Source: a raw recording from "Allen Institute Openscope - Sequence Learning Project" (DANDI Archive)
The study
Head-fixed mice on a running wheel passively watch three 2 s greyscale natural movie clips (A, B, C) while multi-plane two-photon imaging records four visual cortical areas at two depths each. Random-order sessions come before and after training on the fixed sequence A-B-C. The study asks whether cortical neurons come to predict a learned sequence, and whether this is common to several areas.

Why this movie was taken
It is one of many recordings, not chosen for what it shows and possibly uneventful. It is from a random-order session, with 3 earlier training sessions on record. Mouse 687158 (awake female, 133 days, Cux2-CreERT2;Camk2a-tTA;Ai93) has GCaMP6f in upper-layer excitatory neurons, brighter when a cell fires. One plane, anteromedial visual cortex (AM), 237 µm deep. Left: fluorescence. Right: dF/F against each pixel's median in this clip, 0% black to +41% white; flickering speckle is noise. 59.32 s, 142 frames about 0.42 s apart, each averaging 4 raw frames, so brief events are blurred. Pixels 1.17 µm. Motion-corrected, cropped, shrunk, smoothed. Measured running speed 0 throughout. Onsets (s): B -1.2, C 0.8, B 2.8, grey 4.8-10.8 (four), C 12.8, grey 14.8, B 16.8, grey 18.8, B 20.8, grey 22.8, B 24.8, C 26.8, B 28.8, A 30.8, grey 32.9, C 34.9, grey 36.9 and 38.9, A 40.9, C 42.9, grey 44.9 and 46.9, C 48.9, grey 50.9-54.9 (three), C 56.9, grey 58.9.

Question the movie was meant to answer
Which cells in this field change in brightness, when, and does any change relate to the clips or grey screen?

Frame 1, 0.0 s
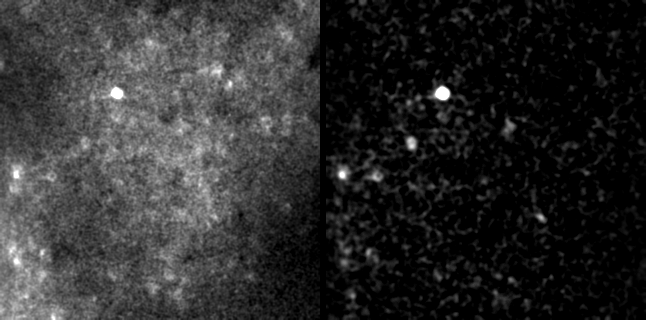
This field holds layer 2/3 excitatory neurons of the anteromedial area, a higher visual area that receives input from primary visual cortex and other regions. When one of these cells spikes, calcium enters through voltage-gated channels and binds GCaMP6f, which brightens within about a hundred milliseconds and fades over several hundred more, so each frame sums recent firing. Most upper-layer neurons fire sparsely, and much of the diffuse glow is probably neuropil, the dendrites and axons packed between somata. The experiment asks whether cells follow particular clips, the grey screen, or expectations left by earlier training; in this random order no clip reliably predicts the next, and the mouse is sitting still.

Clip B has been on for 1.2 s, and a small subset of cells is active. One compact soma dominates, far above its own median and saturating the dF/F scale, so it has probably just fired a burst. A second cell below it, one near the field's edge and its ring-shaped neighbour are more modestly raised; the ring fits GCaMP filling cytoplasm but sparing the nucleus. Most of the field sits near baseline. One frame cannot separate a response to B from spontaneous firing; the later B onsets will test that.

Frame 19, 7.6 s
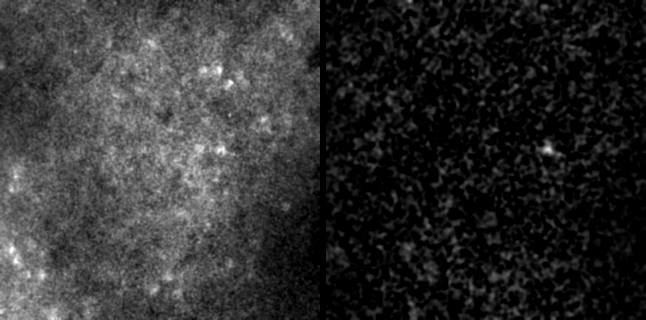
The cell that dominated at the start stays active through most of the first B, C and second B, then falls silent under the grey screen, the first hint of a stimulus-linked response. Its GCaMP6f signal drops to about half its opening level 0.5-0.9 s into C but does not reach baseline. It is back near full scale 1.3 s into C, dips around the start of B, saturates again about 1 s into B, is still high just after grey begins at 4.8 s, and has almost decayed by 6.3 s. Firing in C argues against strict B selectivity; it could reflect a feature shared by the clips or a long spontaneous episode.

A weaker cell beside it is raised with it at 1.7-2.9 s, so the two may share input. A different soma flares 1.3 s into C, stays saturated into the start of B and has mostly faded by 3.8 s, which suggests sustained or repeated firing. Grey does not silence the population: one soma jumps to full scale at 5.5 s, 0.7 s after the clip ends, and holds there for about a second, several scattered cells join it at 6.3 s, and all have faded by 7.6 s, when one other is modestly raised. The first soma's timing would suit an offset response, but one example cannot exclude spontaneous firing.

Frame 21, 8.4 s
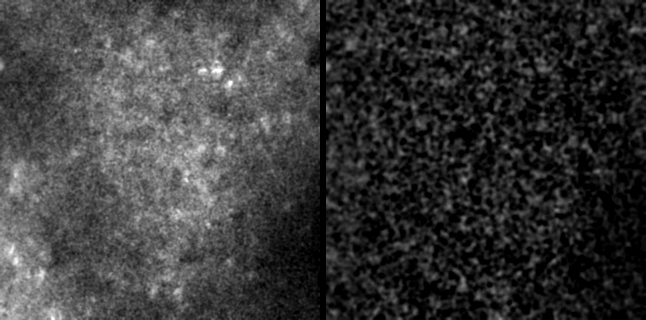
The one cell still raised at 7.6 s stops firing, and by 8.4 s no soma stands out from the noise, more than 3 s into grey. That cell loses most of its GCaMP6f signal within one frame (about 0.4 s) and is at the noise level by the next. This is about as fast as the indicator clears calcium after a short burst, with no sign of sustained firing. Its activity began and ended within unchanging grey, which supports spontaneous firing.

The cell that fired during both B clips also stays silent, consistent with its needing visual drive, though sparse firing alone could leave it quiet this long.

The tissue between the somata is not quiet. Fluorescence across the whole field climbs by about 5% from 7.2 to 8.4 s, while the fixed pattern of bright cells and dark gaps stays the same. That favours a shared rise in neuropil activity, the summed calcium of many dendrites and axons, over a change of focus. In mouse V1 such stimulus-independent neuropil fluctuations are coherent over at least 200 µm (PMC5519560). Since the screen has not changed, the input is probably internal.

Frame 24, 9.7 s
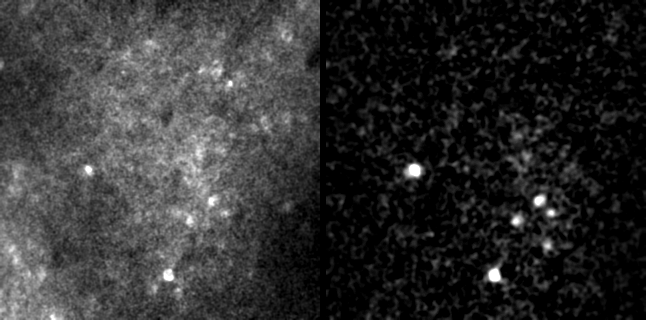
The field breaks its somatic silence with a burst of nearly synchronous firing, although the mouse still sees only grey and is not running. At 8.8 s a thin, curved neurite and a cell-sized spot near its end brighten together and are gone by 9.3 s. This fits a brief calcium signal in a dendrite or axon lying in the plane, though the spot need not be its parent soma.

By 9.3 s several scattered somata are modestly raised. One of them climbs to saturation by 9.7 s, so it probably kept firing, while others fade. Another soma goes from baseline to saturation in a single frame, and three cells light up around one already active, forming a loose cluster. The soma that jumps is the one that saturated just after the first switch to grey, and one of its partners now was also active with it then, so some of these cells tend to fire in the same episodes.

The 8.8 s grey onset brings no change of image, so this looks like spontaneous, loosely coordinated activity. The field-wide neuropil rise came first, from about 8 s, and eases as the somata peak, so the burst probably follows a wave of shared input, from recurrent circuits or an arousal shift not measured here.

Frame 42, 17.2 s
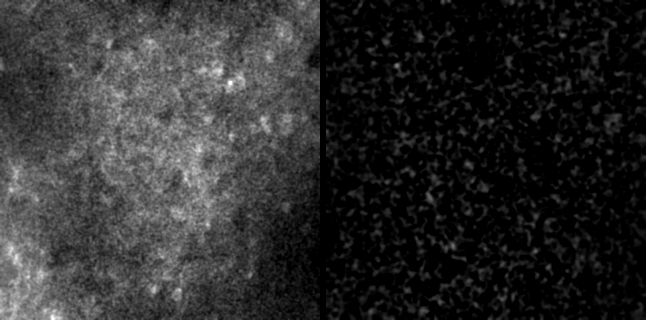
The grey-screen episode moves through different cells for about 3 s more, then dies away around the start of clip C, leaving the field nearly silent. By 10.9 s one of the two saturated somata has partly faded and the loose cluster is down to two weak cells, while new cells have brightened elsewhere. That soma then fires again, rising at 11.4 s and once more at 12.6 s, so it produced at least three bursts. The other stays near full scale until 11.8 s, about 2 s of sustained or repeated firing, and fades after it. Two further somata saturate, one at 11.4-12.2 s and one at 12.6 s. Membership turns over, but individual cells can also re-enter within a second.

Clip C, on at 12.8 s, recruits little: one soma is weakly raised at 13.0-13.9 s, and a second brightens at 13.9 s and outlasts the clip, so it does not stop with it. The soma that flared late in the first C stays quiet, which weakens a C link. Whether C suppressed activity or the episode simply ended is unclear. At 17.2 s, 0.4 s into B, no soma stands out, still too early to judge the B response.

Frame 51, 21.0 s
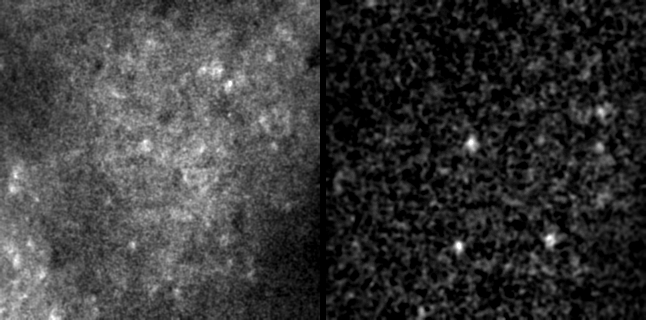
One soma fires strongly late in this third B, and then a new run of scattered firing begins under grey. It is not the cell that fired in both earlier B showings: that one stays close to baseline throughout this clip and shows at most a faint rise at 1.7 s, so its link to B weakens. The new soma had been weakly raised near the end of the second B. It fades to a weak, nucleus-sparing ring 0.6 s into grey, rises slightly at 19.8 s, probably from a few more spikes, and is near baseline by 20.2 s.

Under grey, one cell brightens just as the screen changes at 18.9 s, a second joins at 19.3 s, and both have gone by 19.8 s, when a third saturates and then decays. A small soma is also raised at 19.8 s, fades almost completely by 20.6 s and fires afresh at 21.0 s, just after B begins. Several more cells brighten in that same frame, together with a field-wide rise in the neuropil. This comes only 0.2 s after onset and in an averaged frame, so spontaneous activity remains as plausible as a visual response.

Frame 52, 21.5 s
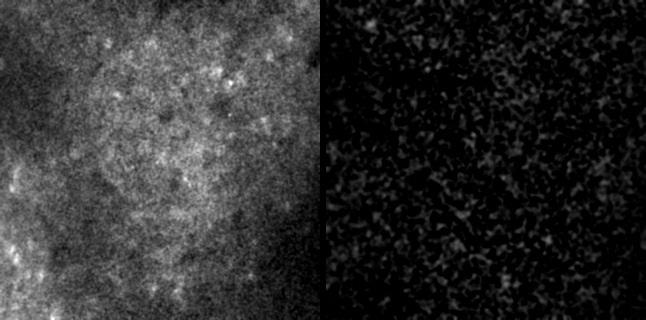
The surge at the start of the fourth B lasts only one frame. About 0.7 s into the clip the cells active at 21.0 s are fading together: the three brightest somata keep about a quarter to a third of their GCaMP6f signal and the two weaker ones are at the noise level. Other cells in this field fade by a similar fraction per frame, so calcium clearing after a brief, shared bout of spikes explains the loss without anything having to switch the cells off.

The neuropil falls with them, back close to its level just before B. It had risen about 5% in a single frame at 21.0 s, so the unusual event is the rise, and what follows is a return. The fixed pattern of cells and dark gaps is the same before and after, which gives no sign of a depth shift. A short pulse of common input to somata and neuropil is the simpler reading. It followed B's onset, but whether B caused it needs the other showings; nothing here shows B suppressing the population.

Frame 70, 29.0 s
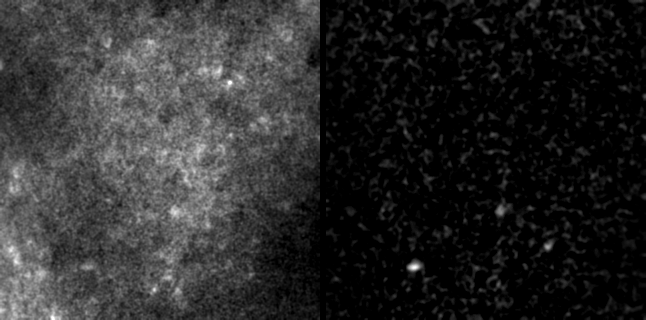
The field produces its strongest burst of this interval late in the fifth B: about 1.7 s into the clip six cells are raised, several at or near full scale, although almost none of them stood out 0.4 s in. One of the six is the cell that dominated the first two B showings, active again after staying near baseline through the third and fourth. Shared drive from late in B would fit, but none of the six matches the modestly raised cells 1.9 s into the fourth B, and another was already weakly active in the intervening grey. A B response, if real, is therefore unreliable.

In that grey, the soma that fired soon after the first switch to grey reaches full scale at 23.6 s, 0.8 s after B ends. It stayed silent after the third B, but every strong burst so far has come under grey.

The six cells fade over the first second of C and are quiet at 27.8 s, as expected for clearing GCaMP6f. Two of them fire again from 28.2 s, late in C, and are still raised at 29.0 s with a third cell. Their firing therefore began in C, and individual neurons clearly recur.

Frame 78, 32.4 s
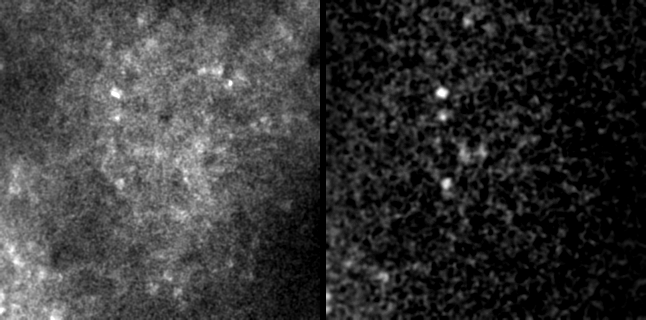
During clip A's first showing, a new group of cells builds up, but its leading members have been seen before. One soma flares alone at 31.5 s, 0.7 s into the clip, and fades. A neighbouring pair, at baseline 0.3 s in, is clearly raised by 1.2 s. The stronger of the two is the cell that dominated the first two B showings, and its weaker partner was raised with it early on. By 1.6 s that cell is near full scale again, and another soma and a broken, ring-like patch between it and the pair have joined. The pair therefore fires in more than one clip, and A cannot be its only driver. A cell at the field's edge was already active at 30.7 s, just before onset, so not all firing here can be credited to A. The later A at 40.9 s is the test.

The dF/F background rises with these cells, more on their side of the field than the other. The pattern of cells and dark gaps does not change, so regional neuropil input is likelier than a tilt or depth change.

The preceding B weakens the late-B idea further: the cells active at its start fade, one soma flares briefly, and at 1.5 s no cell stands out. The few raised at 1.9 s do not reproduce the earlier six-cell burst.

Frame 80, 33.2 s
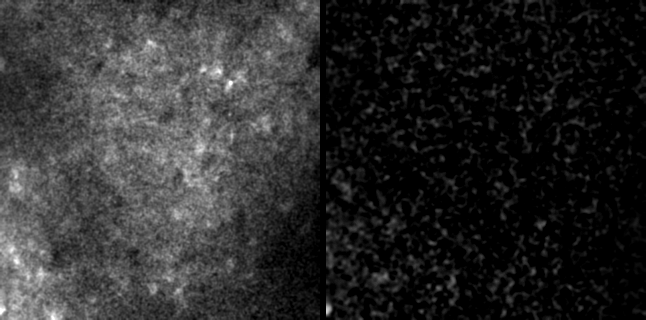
The group of cells that built up during clip A falls silent together, and no new soma takes over in the first 0.3 s of grey. By 32.8 s, about when A ends, the brightest soma keeps about a third of its GCaMP6f signal, its neighbour at most a trace, the other bright soma is gone, and the ring-like patch persists only faintly. By 33.2 s none of them stands out. Most of the loss comes before or around the switch to grey, so grey itself probably did not silence them. Their firing may simply have stopped as A's content changed, or a spontaneous episode ended.

Fading over one to two frames is ordinary for these cells once spiking stops. The neuropil stays raised at 32.8 s and falls most by 33.2 s, after the somata dim and just after the clip gives way to grey. Losing visual drive would fit that later fall, as would the end of an internal fluctuation. The bright spot cut off by the field's edge cannot be judged as a cell.

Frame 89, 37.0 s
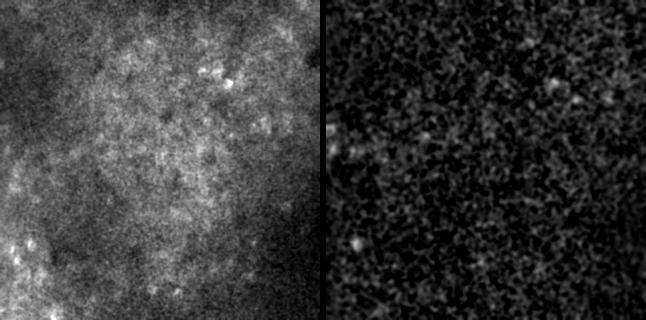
One soma fires repeatedly through clip C, the most sustained activity since the opening B cell tied to a single clip showing. It is at baseline late in grey (34.5 s) and already near full scale at 34.9 s, as C begins. It dips slightly at 35.8 s, saturates at 36.2 s and is still raised at 37.0 s, just after grey begins. The second rise needs new calcium entry, so it probably fired at least two bursts. Its onset coincides with C's to within one averaged frame, so a fast response is possible, but firing that began at the end of grey is not excluded. Earlier C showings did not recruit it, so the later ones must test this link.

Other cells turn over as before. Two somata flare in grey at 34.5 s and are gone by 35.3 s, when a different one brightens briefly. A pair appears only at 36.2 s, another soma only at 36.6 s, and a weak ring-shaped cell at 37.0 s.

The dF/F background climbs from its low at 34.1 s across both grey and C, most steeply during C, and peaks as the clip ends. The image structure holds steady, so this is probably neuropil activity; visual drive may add to it but did not start it.

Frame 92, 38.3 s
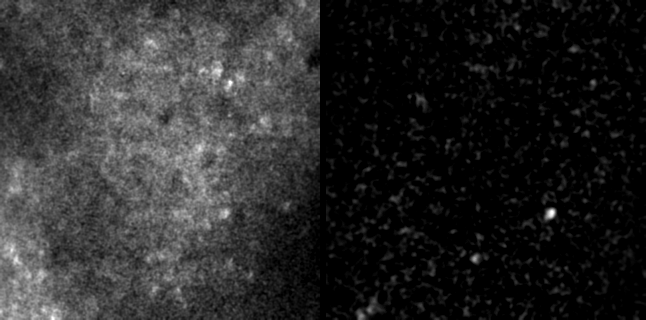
The neuron that fired through clip C stops within about half a second of grey beginning. Its GCaMP6f signal is gone at 37.4 s, and the weak ring-shaped cell drops out with it. The neuropil falls across the field in the same frame, while the pattern of cells and dark gaps stays sharp. Loss of visual drive would fit both, but one offset cannot show that C was driving them.

Grey does not keep the population quiet. At 37.9 s, two somata brighten briefly and a third, weaker one appears; only the third is still raised at 38.3 s. By then another soma has gone from baseline to near full scale in a single frame, probably with a burst of spikes, and faint activity appears near the field's edge. That soma belonged to the loose cluster of the first grey episode and had also fired during the first C. Its new burst comes 1.4 s into unchanging grey, which favours spontaneous or internally driven firing. The background is lower again as this soma flares, so its calcium rise is not part of a field-wide brightening.

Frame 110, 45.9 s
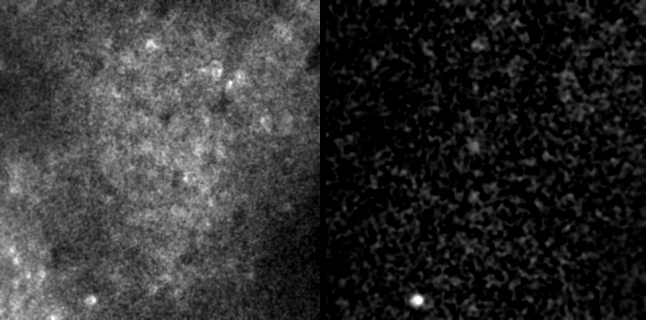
Clip A's second showing recruits a different set of cells from its first, which weakens the idea that A drove the earlier group. The population had gone quiet under grey: the soma that flared at 38.3 s saturates at 38.7-39.1 s, probably from further spikes, and is silent by 40.8 s. At 42.1 s, when the earlier pair was already raised, no soma stands out. At 42.5 s, 1.6 s into A, three somata brighten at once, one above full scale, but the pair stays at baseline. Only a spot cut off by the field's edge appears in both. Cells late in A were thus active twice, though not the same ones.

The C link of the sustained neuron also weakens: it stays silent in this C. Several spots brighten close together 0.8 s in. At 1.7 s the soma that flared late in the first C saturates, with a ring-shaped cell fading nearby. It dims, rises again 0.5 s into grey and fades by 45.9 s, when a different soma saturates, so turnover continues without visual drive.

The dF/F background rises early in A, more on one side of the field, as in the first A. It drops sharply at 45.0 s, as C gives way to grey, but recovers within a second. Neuropil activity fits, with any visual contribution unproven.

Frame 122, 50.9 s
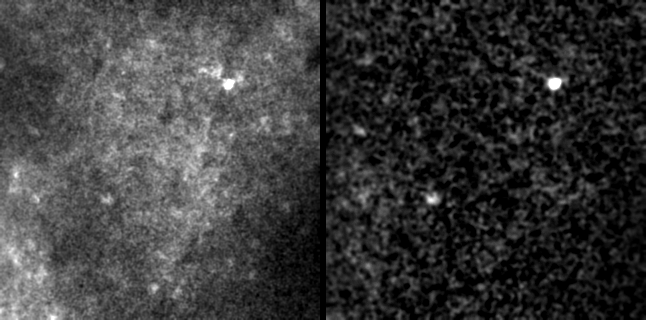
The same soma fires strongly twice, once in grey and once around the start of clip C, so its activity cannot be specific to C. It saturates at 45.9 s, is silent by 46.7 s and saturates again at the same position at 49.2 s, 0.3 s after C begins. It had also fired just as grey began at 18.9 s. It was still quiet at 48.4 s and barely raised at 48.8 s, so visual drive is possible, but the second burst could also have begun just before onset.

Between its bursts grey is sparse, with only weak, brief signals from different cells. As C continues the active set turns over: by 50.1 s that soma is quiet while an elongated cell and a closely spaced pair are bright. By 50.9 s these have faded too, and another soma saturates, at the position of the weak ring seen as an earlier C ended at 37.0 s. The moderately raised cell with it is the soma that flared late in the first C and again late in the fifth, so three of the six C showings so far have ended with it active. That is the most clip-like timing in this field, though three showings lacked it.

The neuropil is low at 48.4-49.2 s, rises during C and jumps across the field at 50.9 s, as these two cells fire.

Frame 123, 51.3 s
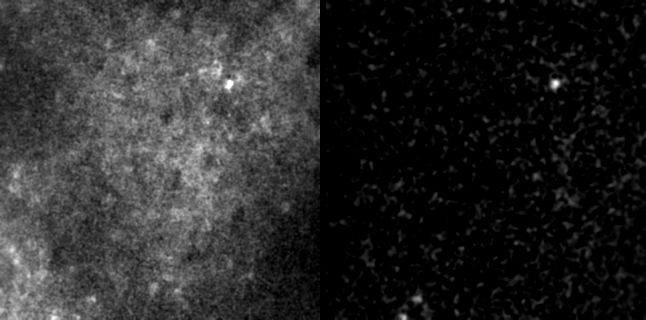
About 0.4 s into grey, activity largely drops away, though not in every cell. The soma that saturated at the end of C keeps a smaller, bright remnant of its GCaMP6f signal, as expected if firing has stopped and calcium is clearing. The moderately raised cell is nearly gone. Two small spots near the field's edge brighten while the surrounding signal falls, so this is not a field-wide brightening. One of them is the soma that saturated early in C, so it has probably fired a few more spikes; the other is cut off by the edge.

The dF/F background collapses by about 6% across the field, most strongly on one side, ending the jump it made one frame earlier. The resting pattern of cells and dark gaps at 51.3 s matches its usual form, so the collapse looks like the end of a short, shared burst of neuropil activity; the match was slightly poorer at 50.9 s, and a small movement in that frame is not excluded. Similar drops followed the clip-to-grey switches at 32.9, 36.9 and 44.9 s, so neuropil losing visual drive deserves consideration, although the background also fell during clips and within grey.

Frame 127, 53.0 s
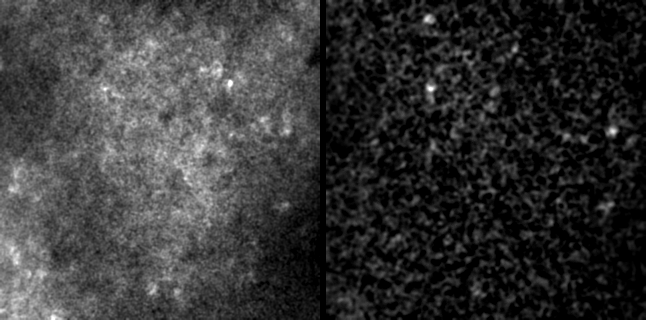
Under unchanging grey, activity passes quickly among different cells, with no sustained group. The soma left bright after clip C has only a faint trace at 51.7 s, then brightens again at 52.6 s and is nearly gone by 53.0 s. This suggests a few further spikes without a clip. The two spots near the field's edge vanish by 51.7 s, so neither kept firing.

Another soma jumps to full scale at 52.2 s, probably with a burst, yet is lost one frame later, faster than most cells here fade. It is the soma that flared alone early in the first A, so that flare was not specific to A. One weakly active cell strengthens at 52.6 s, then fades as several different cells brighten at 53.0 s.

The dF/F background also jumps across the field at 53.0 s, with no clear change in the pattern of cells and dark gaps. The nominal 52.9 s onset changes no image, so a pulse of shared internal input to neuropil and somata is likelier than visual drive.

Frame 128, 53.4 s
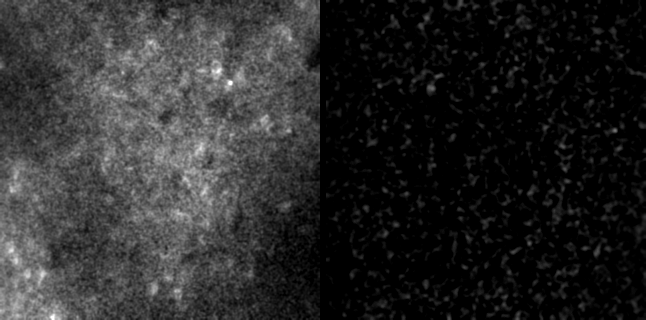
The brief group of active cells at 53.0 s fades within one frame, and no new cells replace it. The three clearest keep between a third and a half of their GCaMP6f signal, which is how cells in this field usually fade once firing stops, so nothing beyond a short, shared bout of spikes is needed.

The neuropil collapses with them across the whole field, undoing its jump one frame earlier. The fixed pattern of bright cells and dark gaps matches its usual form in both frames, so a depth shift is not supported. Somata and neuropil rising and falling together within about 0.4 s fits a brief pulse of common input, like the one-frame surge at 21.0 s.

The screen has been grey for 2.5 s, so a collapse like those after clip offsets does not require loss of visual drive.

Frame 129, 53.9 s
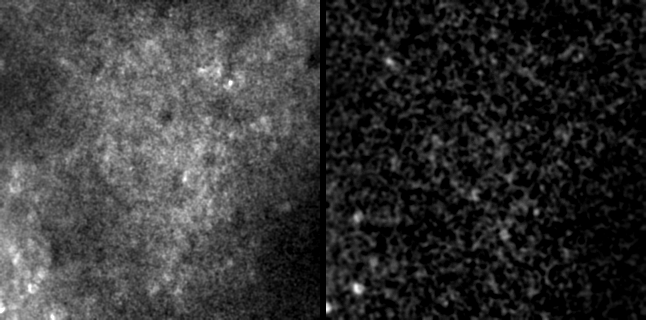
A few separated cells become active again about 3 s into grey, so this firing needs no clip. One compact, soma-sized spot goes from the noise level to near full scale in a single frame and also stands out in resting fluorescence, which fits a short burst of spikes. A second nearby and a third far across the field rise more modestly. Another bright spot is cut off by the field's edge and cannot be judged as a cell; it had also been bright at the end of both A showings.

The dF/F background recovers across the field, more strongly on the side of the brightest spots, so this second surge comes within a second of the last. The pattern of cells and dark gaps matches its usual form slightly less well here than in the neighbouring frames, so a small movement is possible, but it is within the range seen when many cells are active. Shared neuropil activity remains the likelier cause. The clearest remnant left at 53.4 s fades rather than returning with the background, so that cell had probably stopped firing. The new spots are far brighter than their surroundings, so local calcium rises are likely, but they need to persist to exclude structures moving into focus.

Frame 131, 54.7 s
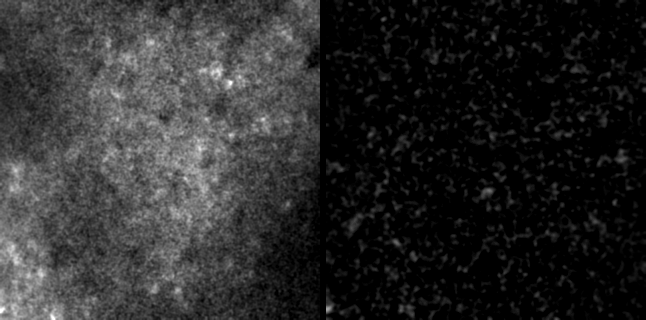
The active set turns over once more under grey and then falls silent, nearly 4 s after the last clip ended. At 54.3 s the soma that had just neared full scale keeps only about a quarter of its GCaMP6f signal, and the cell far across the field is lost. Other compact spots appear instead, including one about a cell's width from a spot active at 53.9 s, probably a neighbour. By 54.7 s these too have gone and only faint patches near the noise remain.

No 53.9 s soma clearly persists, so brief spiking is the plausible reading. The brightest soma dims before the main fall in the dF/F background, which comes between 54.3 and 54.7 s and is field-wide. Somata fading first and neuropil later argues against one abrupt shift causing both, and the pattern of cells and dark gaps is the same in the two frames, so back-and-forth depth movement is not needed. The neuropil has now surged and subsided twice in under two seconds of unchanging grey, which must be internally driven if it is neural.

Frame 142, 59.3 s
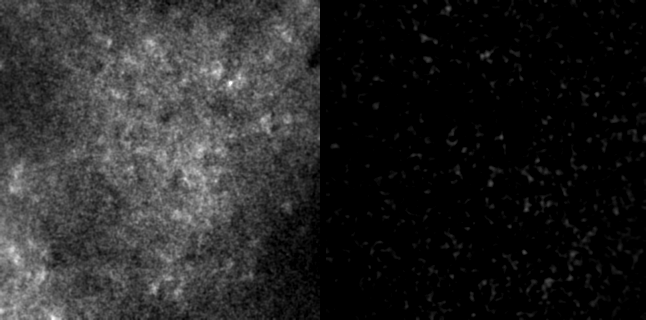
The population stays nearly silent through the last clip C, and no cell that fired in earlier C showings responds again. At 55.5 s, still under grey, one soma is modestly raised beside a fainter, possibly ring-shaped patch. Both are gone by 56.4 s, before C begins, so this was probably a small spontaneous calcium event. Throughout C no soma rises clearly above the noise, including the one that fired late in three of the six earlier showings, and by 0.4 s into the final grey the field is among its quietest. Isolated spikes could still be missed: even in close-up recordings from this transgenic line, only about 40% of single spikes were detected (PMC8060029).

The neuropil stays low, with small rises and falls in grey and within C itself, so it does not simply follow the screen.

Over this minute, individual neurons clearly flare and many recur, in both clips and grey, but none shows a consistent link to a clip. With few repeats and coarse sampling, weak or population-level visual coding is not excluded.

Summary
Layer 2/3 excitatory neurons in AM fire sparsely. Spikes admit calcium, GCaMP6f brightens, and the signal decays within about a second. In this resting mouse the active set turned over continually, but several cells recurred. One soma was active through most of the first B, C and second B (0.0-5.0 s) and fired again late in the fifth B (26.5 s) and the first A (32.4 s). Under grey, scattered cells became active from about 9.3 s and the episode ended near 12.6 s. Several cells surged together at 21.0 s, six were raised late in the fifth B, a group built up in the first A (about 32 s), and a different group late in the second (42.5 s). One soma fired through C from 34.9 s to 37.0 s; another saturated in grey at 45.9 s and early in C at 49.2 s. Firing continued under grey (52.2-54.3 s), then nearly stopped through the last C to 59.3 s. The diffuse background rose and fell by up to about 6%, sometimes within one frame. The fixed image pattern barely changed, so shared neuropil activity is likelier than depth movement.

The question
Partly. The movie clearly shows which cells change and roughly when: 0.0, 5.5, 9.7, 21.0, 26.5, 32.4, 36.2, 42.5, 44.6, 45.9, 49.2 and 52.2 s give good examples. It does not establish a link to any clip or to grey. The closest candidates each fail in some repeats. The opening soma rose only during clips, but in just three of six B showings and also in one C and one A. Another fired late in three of seven C showings (2.1, 44.6, 50.9 s). A third burst only under grey (5.5, 9.7, 23.6 s). Among the 80 strongest positions, matches to the screen schedule were about as frequent as when the schedule was shifted arbitrarily in time. Firing at 9.7, 38.3 and 52.2 s came well into grey, so it did not need a clip. A has only two showings, and 0.42 s averaging and missed single spikes leave weak or population coding possible.

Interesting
1. Several cells brightened nearly together under grey (9.3-9.7 s), without running, about a second after the neuropil began to rise. This could reflect shared recurrent input or an arousal fluctuation. I am fairly sure of the order, unsure of the cause. Pupil and face video, and tests for recurring groups against shuffled traces, would help.

2. The neuropil dropped around seven of eight clip-to-grey switches (by about 2% on average) but did not, on average, at grey-to-grey boundaries. It may lose visual drive when a clip ends. My confidence is low to moderate: I noticed this after looking, similar surges and drops occur within grey (53.0-54.7 s), and two other clips from this mouse do not show it. Averaging all offsets in the session, with simultaneous planes and body video to exclude movement, would test it.

3. The soma active late in three C showings, each time at 1.3-2.0 s into the clip, has the most clip-like timing here. It was absent from the other four. My confidence in a visual role is low, because many cells were compared. Its neuropil-corrected full-rate trace, averaged over every C in the session, would settle this.

